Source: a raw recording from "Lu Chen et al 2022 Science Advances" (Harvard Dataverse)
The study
Six awake, head-fixed mice were each filmed in six sessions (air, heat or von Frey filament to the face; whiskers full or trimmed), with a miniscope over barrel cortex and a behaviour camera. Other mice had fibre photometry. The authors' code scores stimuli, whisking and wiping.

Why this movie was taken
It is one recording of that set: C57 mouse c2h5 on a wheel, whiskers trimmed off, in a session of innocuous hand-delivered air puffs (up to 1 s, every 20-30 s) to the whisker pad. Neurons in layer 2/3 around the C2 barrel express synapsin-GCaMP6f, which brightens when calcium rises. Large left panel: smoothed local dF/F with broad background changes subtracted (black = each pixel's 30th percentile, white = +6.7%); vessel outlines there can come from motion or blood volume. Top right: raw fluorescence, half size. Bottom right: the mouse; the tool or a fingertip may enter. The excerpt has 160 frames, 0.2 s each (mean of 4 at 20 Hz), covering 117.0-149.0 s of 12 min, and was not chosen for its content. Brain panels are rigidly motion-corrected. Stimulus times were not deposited, whisk cycles are not resolved, camera-miniscope sync is approximate, and pixel size is unknown.

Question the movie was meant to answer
Does calcium activity in this field change with air puffs or the mouse's movements when the whiskers are trimmed, and if so where and when?

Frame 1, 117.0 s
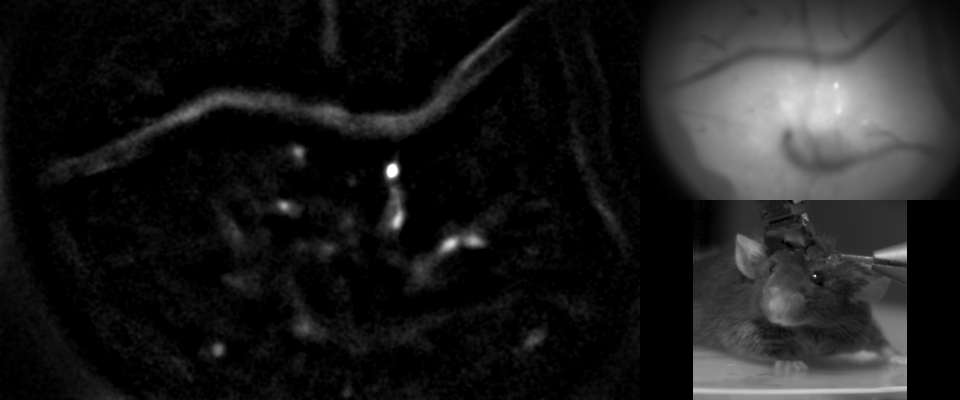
Layer 2/3 of this awake mouse's barrel cortex is in a sparse activity state, with a few cells or small clusters carrying raised calcium while most of the field stays near baseline. Touch normally reaches these neurons from trigeminal afferents through the brainstem and thalamus, largely via layer 4. Strong local inhibition keeps their firing sparse, and motor and neuromodulatory inputs adjust it during whisking or arousal. With the whiskers trimmed, an air puff can still bend fur and stubs and press on skin, so the session asks whether that remaining input, or the animal's own movement, recruits these cells.

The synapsin promoter drives GCaMP6f in both excitatory and inhibitory neurons, so cell type is unknown. One compact, soma-like source beside the large surface vessel is at the top of the scale, probably after recent spiking. Dimmer spots lie scattered on the same side of that vessel, and the elongated patches may be neuropil or several blurred cells. The vessel's own bright band more likely reflects blood volume or slight movement than neuronal calcium. The mouse sits with its eye open and forepaws together on the wheel. A single frame cannot show whether it is moving or was just puffed, so this activity may be spontaneous.

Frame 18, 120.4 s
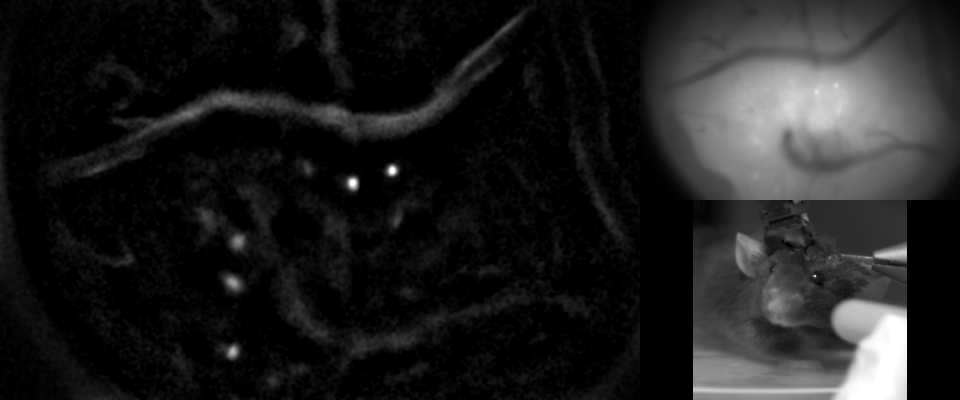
Layer 2/3 cells fire in shifting, sparse combinations while the mouse sits still, before any tool or hand reaches its face. By 117.6 s a small group on the far side of the field from the elongated patches brightens. By 118.2 s another soma beside the original bright one reaches the top of the scale, as those patches fade. GCaMP6f signals usually decay within about a second after brief firing, so the two bright somata, still raised at 120.4 s but dimming, probably kept spiking. This supports the earlier suggestion of spontaneous activity, though unresolved whisking could contribute.

A fingertip holding the tool has entered by 119.8 s, and at 120.4 s it is near the cheek while the mouse's body and forepaws blur with movement. Two cells in the small group rebrighten then, and a third had done so by 119.8 s, before obvious movement. The same group was active without the hand, so touch, arousal, movement or chance could explain this. No puff is visible, and no field-wide response has appeared.

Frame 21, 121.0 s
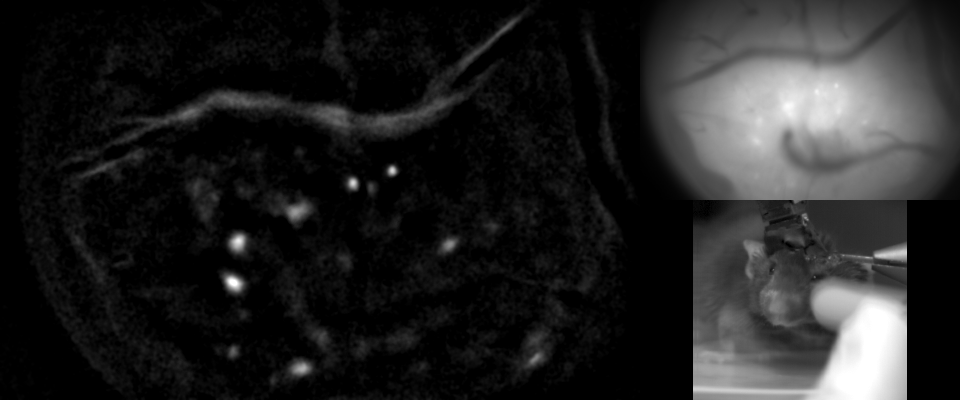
More layer 2/3 cells join the active set as the mouse reacts to the hand at its face, and the whole field brightens with them. By 120.8 s the eye on the hand's side has narrowed to a slit, the visible ear is folding back and the body blurs. The eye has partly reopened at 121.0 s, so this was a brief, blink-like defensive reaction, probably to a puff, contact or the looming hand; airflow itself is invisible.

The blink is not the first event. Two cells of the small group start climbing at 120.4 s, when the body first shifts, and are near the top of the scale by 121.0 s; scattered sources that are faint at 120.6 s are distinct by 120.8 s. Raw fluorescence meanwhile rises almost everywhere, by about 11% over its 120.2 s level, which local background subtraction hides. Diffuse neuropil calcium is the likeliest source, though stray light is possible. The group's third cell and the two original somata dim, partly because their surround is brighter. Trigeminal input, movement or arousal could drive all this, and approximate synchronization prevents ordering them firmly.

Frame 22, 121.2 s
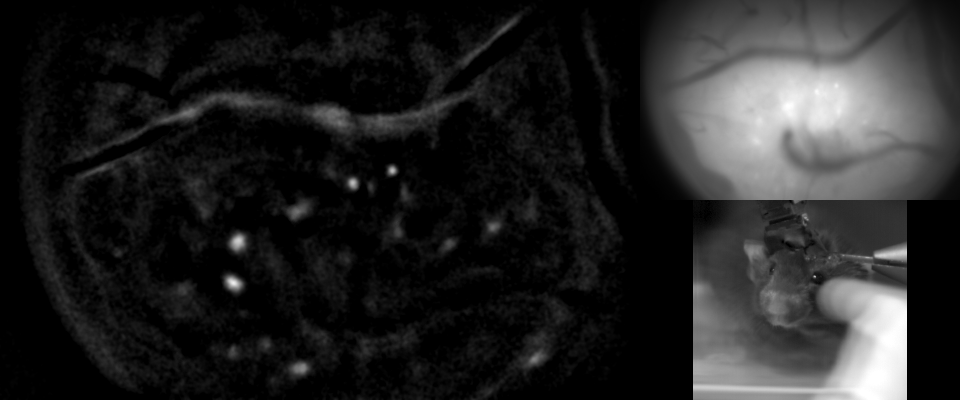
Layer 2/3's field-wide signal peaks as the mouse's blink-like reaction ends: raw fluorescence is now about 16% above its 120.2 s level, nearly everywhere in the field. It brightens cells and vessel regions alike, as out-of-focus light from many active processes would. So widespread neuropil activity, driven by facial input, movement or arousal, is the likeliest reading. The hand was already near the cheek at 120.4 s with little brightening, which makes stray light less likely but does not exclude it.

The eye beside the fingertip opens from a narrow gap to a full, round eye within 0.2 s, while the trunk stays blurred and the forepaws cannot be made out, so the mouse is probably stepping or shifting. On top of the broad signal, single cells turn over: one source across the field from the two brightest cells becomes distinct as its neighbour fades. The brightest cells and the original somata dim slightly, partly against this brighter surround.

Dark edges sharpen along one arm of the large vessel and at the field's side, but the vessel's midline hardly moves. Uneven field-wide brightening or tiny shifts could draw them, so faint patches nearby are weak evidence.

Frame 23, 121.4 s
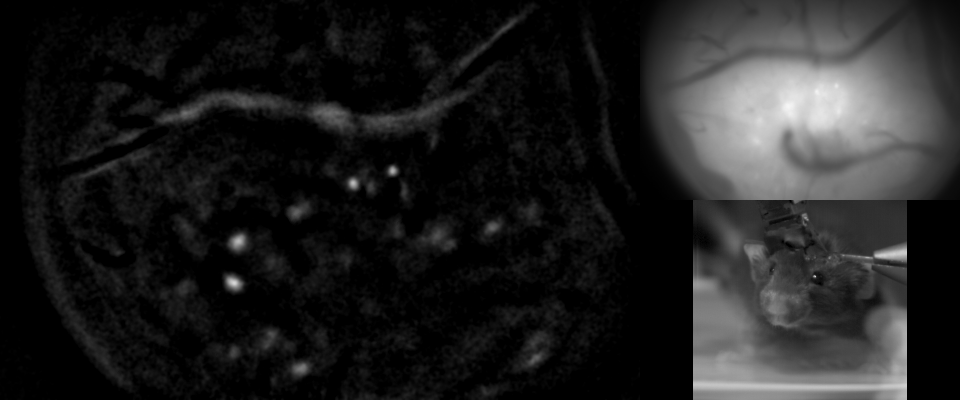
Layer 2/3's field-wide signal starts to fall as the hand withdraws, while much the same single cells stay active, so calcium outlasts the close approach to the face. Raw fluorescence drops about 4% from its peak within 0.2 s, yet remains about 12% above its level at 120.2 s. The fingertip has moved from beside the eye to well clear of the cheek. The mouse's eye stays round and open, but its trunk and the area below its head remain blurred, so it is probably still stepping or shifting.

The two brightest cells dim by only about a tenth, and the two original somata also stay raised. GCaMP6f decay alone could carry these signals over so short a gap, so they do not show continued spiking. On the opposite side of the field, a compact source gives way to a broader, patchy signal, perhaps neighbouring cells or neuropil joining in; the late source beside it persists. Ongoing movement, arousal or residual facial input could explain this.

Dark vessel edges weaken along with the broad signal while the vessel's midline stays put, so faint new patches beside them remain uncertain.

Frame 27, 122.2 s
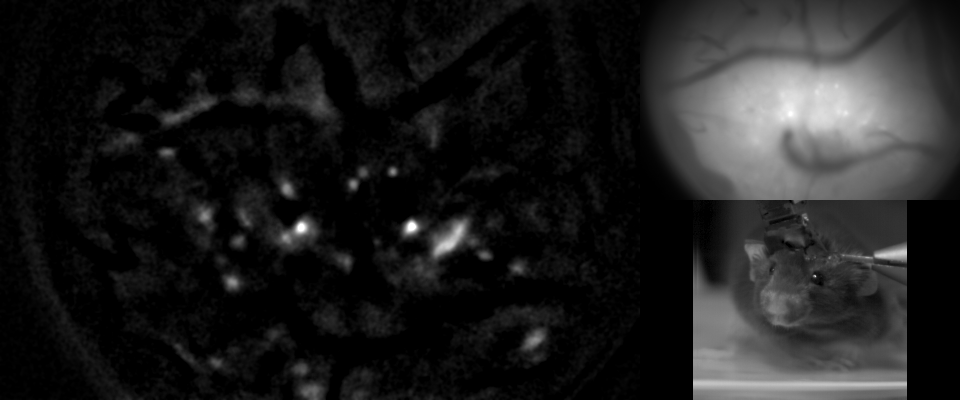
Layer 2/3 recruits a second, stronger set of cells after the hand has gone, while the mouse is still moving. Two compact, soma-like sources near the middle of the field appear by 121.8 s and climb to the top of the scale by 122.2 s. The patchy signal noted earlier condenses into a bright elongated patch, perhaps several blurred cells or neuropil. The steady rise over several frames suggests repeated firing rather than one brief burst. Meanwhile, the two cells that were brightest fade, and a soma that joins the original pair at 121.6 s soon dims. The field-wide signal has fallen to about 7% above its level before the reaction, so this wave builds as the broad one declines.

The hand is out of view by 121.6 s, and the mouse's trunk swings to one side, then back behind its head by 122.2 s. This timing favours movement or arousal over direct facial touch, though delayed sensory or unseen stub input remains possible.

The large vessel's shadow deepens by about a tenth from 121.4 to 122.2 s and widens slightly, while its midline stays in place. It had not deepened at the peak of the field-wide signal, so rising blood volume fits better than displacement or brighter neuropil.

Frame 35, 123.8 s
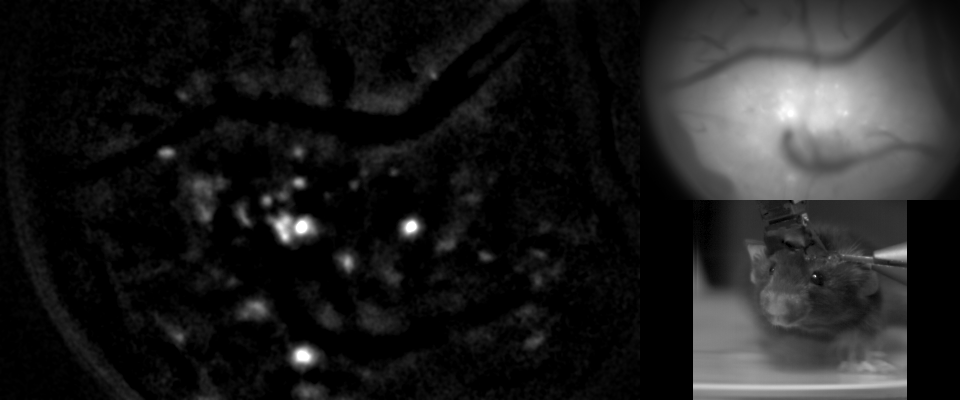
Layer 2/3 activity concentrates into a tight cluster while the mouse keeps moving, with no hand or tool at its face. Around one of the two central somata, neighbouring sources brighten from 122.8 s, and small soma-like ones join by 123.0–123.2 s. A separate source beyond the curved vessel climbs from faint at 122.4 s to the top of the scale by 123.2 s. Meanwhile the elongated patch fades steadily, so this is selective turnover, not a uniform rise. The two central somata remain saturated for over 1.5 s, probably through repeated firing, although clipping hides their exact course.

The mouse's trunk swings from side to side and its paws alternately blur and reappear, suggesting continued stepping. Movement or arousal inputs could therefore sustain these cells, as could local excitation within the cluster; stub input remains possible.

The large vessel's shadow is deepest near 123.0 s, about 16% beyond its level before the reaction, and then holds almost steady. That slow rise, about 2.5 s after the mouse began to move, fits blood volume: in awake mice, haemoglobin in barrel-cortex surface vessels peaks about 3 s after running starts (PMC11931294). Small shifts still add some outlines.

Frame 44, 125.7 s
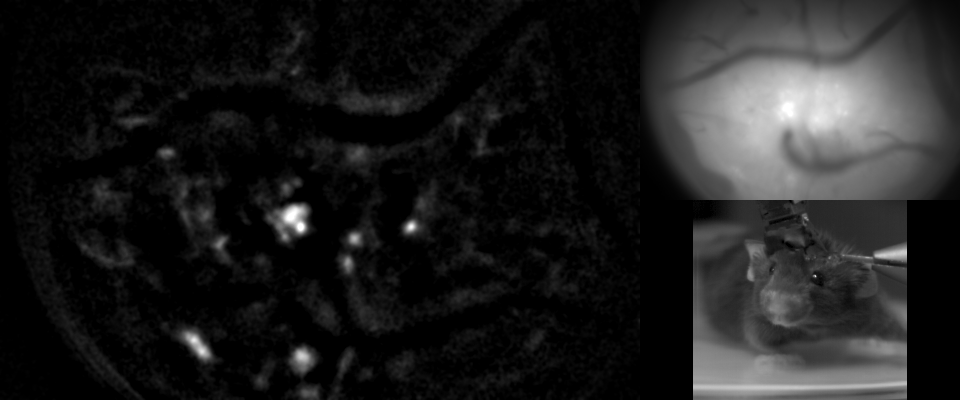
Layer 2/3 activity keeps changing hands during continued movement, so stepping does not hold one fixed set of cells active. The central somata separate in behaviour: the one away from the cluster dims gradually, while the other's cluster stays bright as neighbours catch up with it and small outlying sources fade. The source beyond the curved vessel holds until about 124.6 s, then dims over the next second, as expected when firing slows and GCaMP6f signal decays. By 125.1 s a soma-like source joins one already active between the central somata, and an elongated source near the field edge climbs to the top of the scale by 125.5 s, perhaps blurred neighbouring cells or neuropil.

The mouse's paws alternate, its trunk swings widely by 125.7 s, and its eye stays open with no hand nearby. Movement or arousal could bias which cells fire, but the staggered changes also fit internal network turnover.

The large vessel stays dark, though less so along one arm, and faint curved outlines appear nearby, so displacement still contributes.

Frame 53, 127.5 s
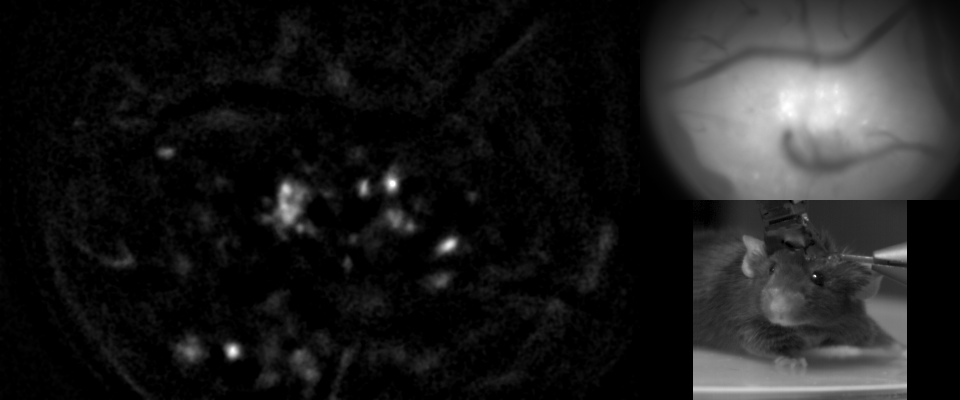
Layer 2/3 keeps recruiting new cells as the mouse slows, so the turnover does not need vigorous stepping. The trunk swings back and the paws still shift until about 127.1 s. By 127.5 s the fur is sharp and the forepaws rest together, at least a brief pause, with no hand near the face.

Within the cluster, the core dims while a neighbouring soma-like source appears by 126.7 s and peaks near 127.1 s. Diffuse signal near the curved vessel gives way to a compact, saturated source by 126.7–126.9 s, probably a firing cell. Two central sources then emerge in turn, and another replaces the fading elongated source near the field edge. These staggered rises fit changing local excitation and inhibition, though lingering arousal or unseen whisking could contribute.

The large vessel's dark outline looks much weaker by 127.5 s, but its shadow in the raw field eases only slowly, by about 2% since 125.7 s. A slow decline fits falling blood volume; a slight shift as the mouse settles probably accounts for the abrupt loss of outline.

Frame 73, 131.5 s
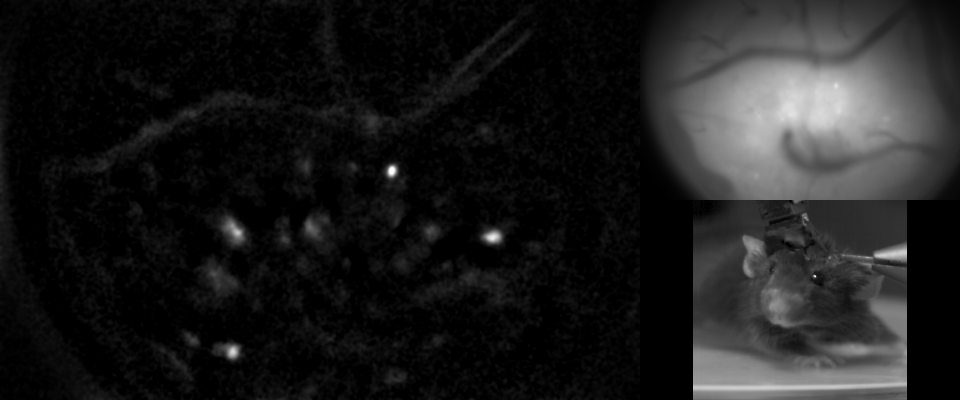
Layer 2/3 quiets as the mouse rests, then single cells re-ignite before it visibly moves again. The cluster that outlasted the stepping shrinks from 128.1 s and is nearly gone by 130.9 s, a decline slower than simple GCaMP6f decay, so firing probably tapered. Raw fluorescence also falls by about 5%, which may reflect falling neuropil activity.

Quieting is not uniform. A soma beside the earlier central source takes over by 128.1 s, fades by 130.1 s, then nears the top of the scale by 130.5 s while the paws still rest together. The soma near the field edge also dims and recovers, and a source beside the cluster emerges by 128.9 s. Another soma across the field is already bright by 131.3 s, just before trunk and paws blur at 131.5 s. With no hand present, these rises look internally driven, though unseen whisking or pre-movement arousal could contribute.

The large vessel and its branch brighten by 130.1 s as their shadow slowly weakens. This gradual return during rest fits blood volume draining away after movement, although parallel edges show that small shifts still contribute.

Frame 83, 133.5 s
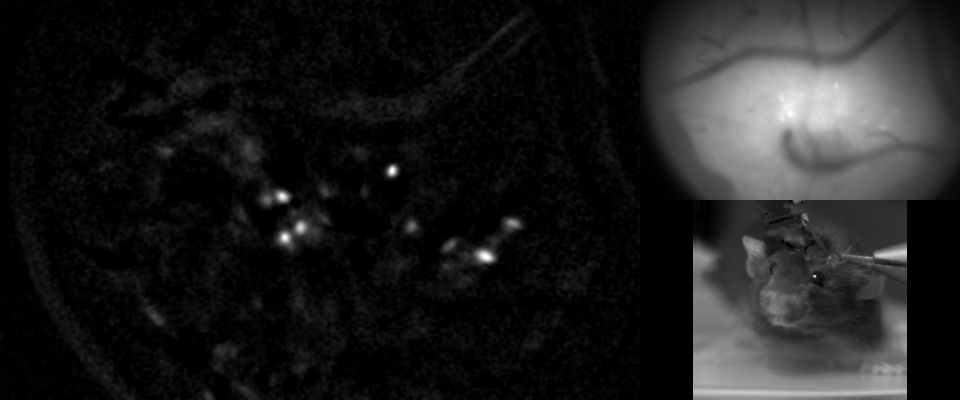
Layer 2/3 is re-engaging through two local groups as the mouse goes from a brief hold to a large body swing, so activity redistributes instead of rising everywhere. In the central group, several sources brighten together by 132.1 s, while paws and fur are fairly sharp. One soma then dominates by 132.9 s, and by 133.5 s two close pairs are bright. In the group across the field, a saturated soma fades as neighbours take turns. Meanwhile the soma near the field edge fades out, whereas the one beside the large vessel stays bright throughout, probably through repeated firing.

The paws blur from 132.5 s and the trunk swings behind the head by 133.5 s. The central rise precedes that swing, which fits preparatory motor or arousal input, spontaneous local excitation, or the smaller earlier movements. The eye stays open and nothing visibly touches the face.

The large vessel's bright band fades gradually, consistent with refilling. Dark-and-bright pairs beside it at 133.5 s indicate displacement, so nearby haze is doubtful neuronal signal.

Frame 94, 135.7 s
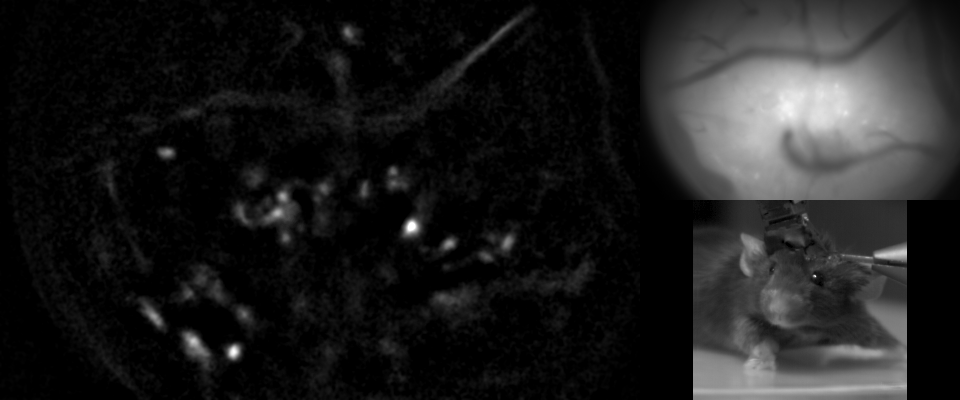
Layer 2/3 activity moves into a third local group while the mouse swings its trunk back out to one side and steps, so one bout of movement again engages different cells in turn. Near the curved field edge, an elongated source strengthens by 134.3 s, a neighbour follows by 134.7 s, and a compact soma-like source is bright by 135.7 s with dimmer ones around it. Small bright points also emerge there in the raw field, supporting real calcium rises. This stepwise order could reflect local excitation or a shared movement or arousal input reaching cells with different thresholds.

Meanwhile, the central pairs fade into a patchier cluster, and the soma beside the large vessel finally dims. A previously faint soma between the older groups saturates by 134.7 s and holds for a second, probably through repeated firing. Dark gaps beside active cells may come from background subtraction, so they do not demonstrate inhibition.

The eye stays open and no hand appears. Vessel outlines brighten by 135.7 s, leaving faint signals along them ambiguous.

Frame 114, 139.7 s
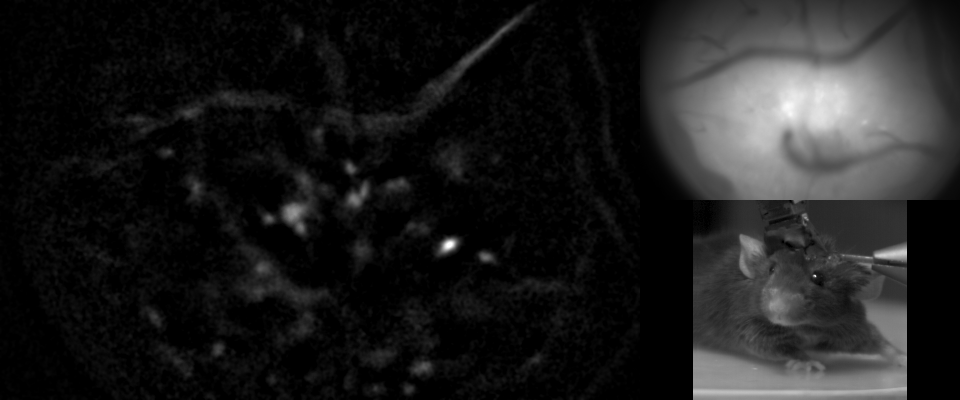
Layer 2/3 mostly winds down its edge group during a pause in stepping, while two other groups keep exchanging active cells. Two further somata, one near the large vessel and one near the edge, peak at 136.3–136.7 s as the mouse slows. Its forepaws come to rest by 137.1 s and hold through 138.3 s, with no hand near the face. Two edge somata still brighten at 137.7–137.9 s in that hold. Across the field, one soma nears the top of the scale at 137.7 s, its neighbour joins by 138.3 s, then outshines it by 138.7 s. That handover begins during the hold and probably reflects shifting local excitation, although whisking or arousal could bias it.

The central group nearly disappears by 137.7 s, then rebuilds: faint signal at 138.3 s becomes a broad source by 139.1 s, with smaller neighbours by 139.7 s. Only the first hint precedes the body and paw movement that resumes at 138.5 s, so pre-movement input or spontaneous re-ignition is possible, but most of the rise overlaps movement.

The large vessel's bright band widens during the pause and weakens after movement resumes. This repeats the brightening seen during rest near 130 s, so lower blood volume is plausible, though the change is small.

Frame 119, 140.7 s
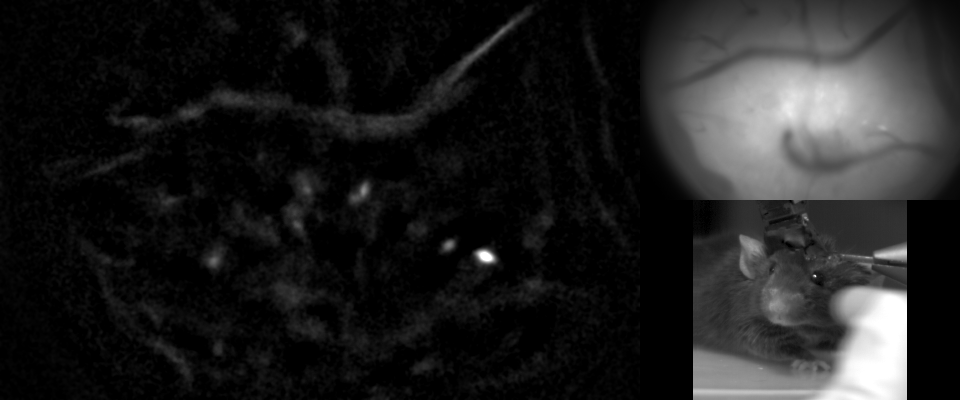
Layer 2/3 quiets as the mouse holds still, even while a hand approaches its face, so the approach alone does not recruit the field. The hand appears at the camera's edge by about 140.1 s and is near the cheek by 140.7 s. The eye stays open, the ear upright and the forepaws in place, with no flinch like that at 120.8 s. Raw fluorescence stays flat, and no puff response is evident yet.

The central sources are bright at 139.9 s, then dim steadily, a decline consistent with reduced firing and GCaMP6f decay. Across the field, the paired somata swap back: the one that led at 137.7 s regains the top of the scale by 140.1 s as its partner fades. This exchange starts before the hand is close, so ongoing local activity is the likelier cause. One other soma-like source emerges by 140.5 s, too isolated to attribute to the approach.

The large vessel brightens again during stillness, fitting lower blood volume, but new lines at the field edges suggest small shifts as well.

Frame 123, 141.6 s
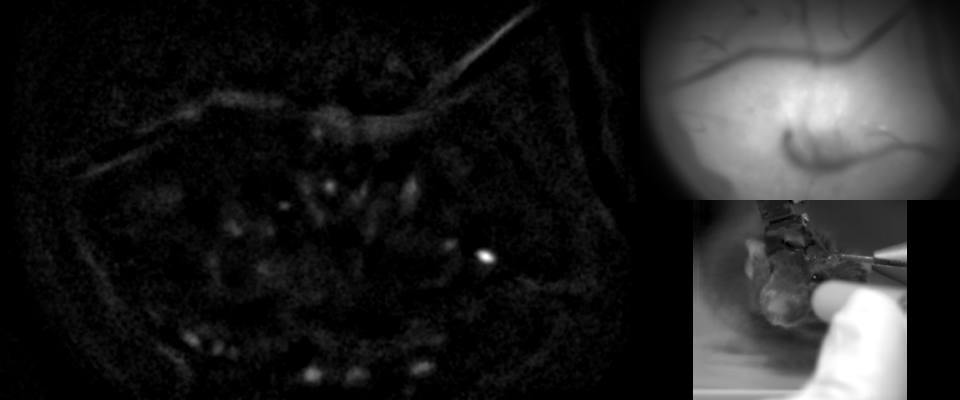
Layer 2/3 recruits a new set of cells as the mouse makes a second blink-like defensive reaction to the hand, repeating the link seen near 120.8 s. Several compact, soma-like sources along the field margin, beyond the curved vessel, are barely visible at 140.9 s and distinct by 141.2 s, as the eye beside the fingertip starts to narrow and the paws and trunk are still fairly steady. By 141.4 s that eye is shut, the visible ear folds back and the body blurs. The eye is partly open again at 141.6 s, when small central sources also appear and raw fluorescence begins to rise across the field, by about 4% since 140.9 s.

The first rise thus precedes vigorous movement, which favours trigeminal input from a puff or light contact, or startle-linked arousal, over stepping. The later central and field-wide rises could reflect movement. Approximate synchronization and the invisible airflow leave this unproven.

Recruitment is selective among single cells: the saturated soma barely changes while its partner dims. Dark edges sharpen at the field's side by 141.6 s without measurable movement of the vessel, so uneven broad brightening may draw them and faint new signals there are less certain.

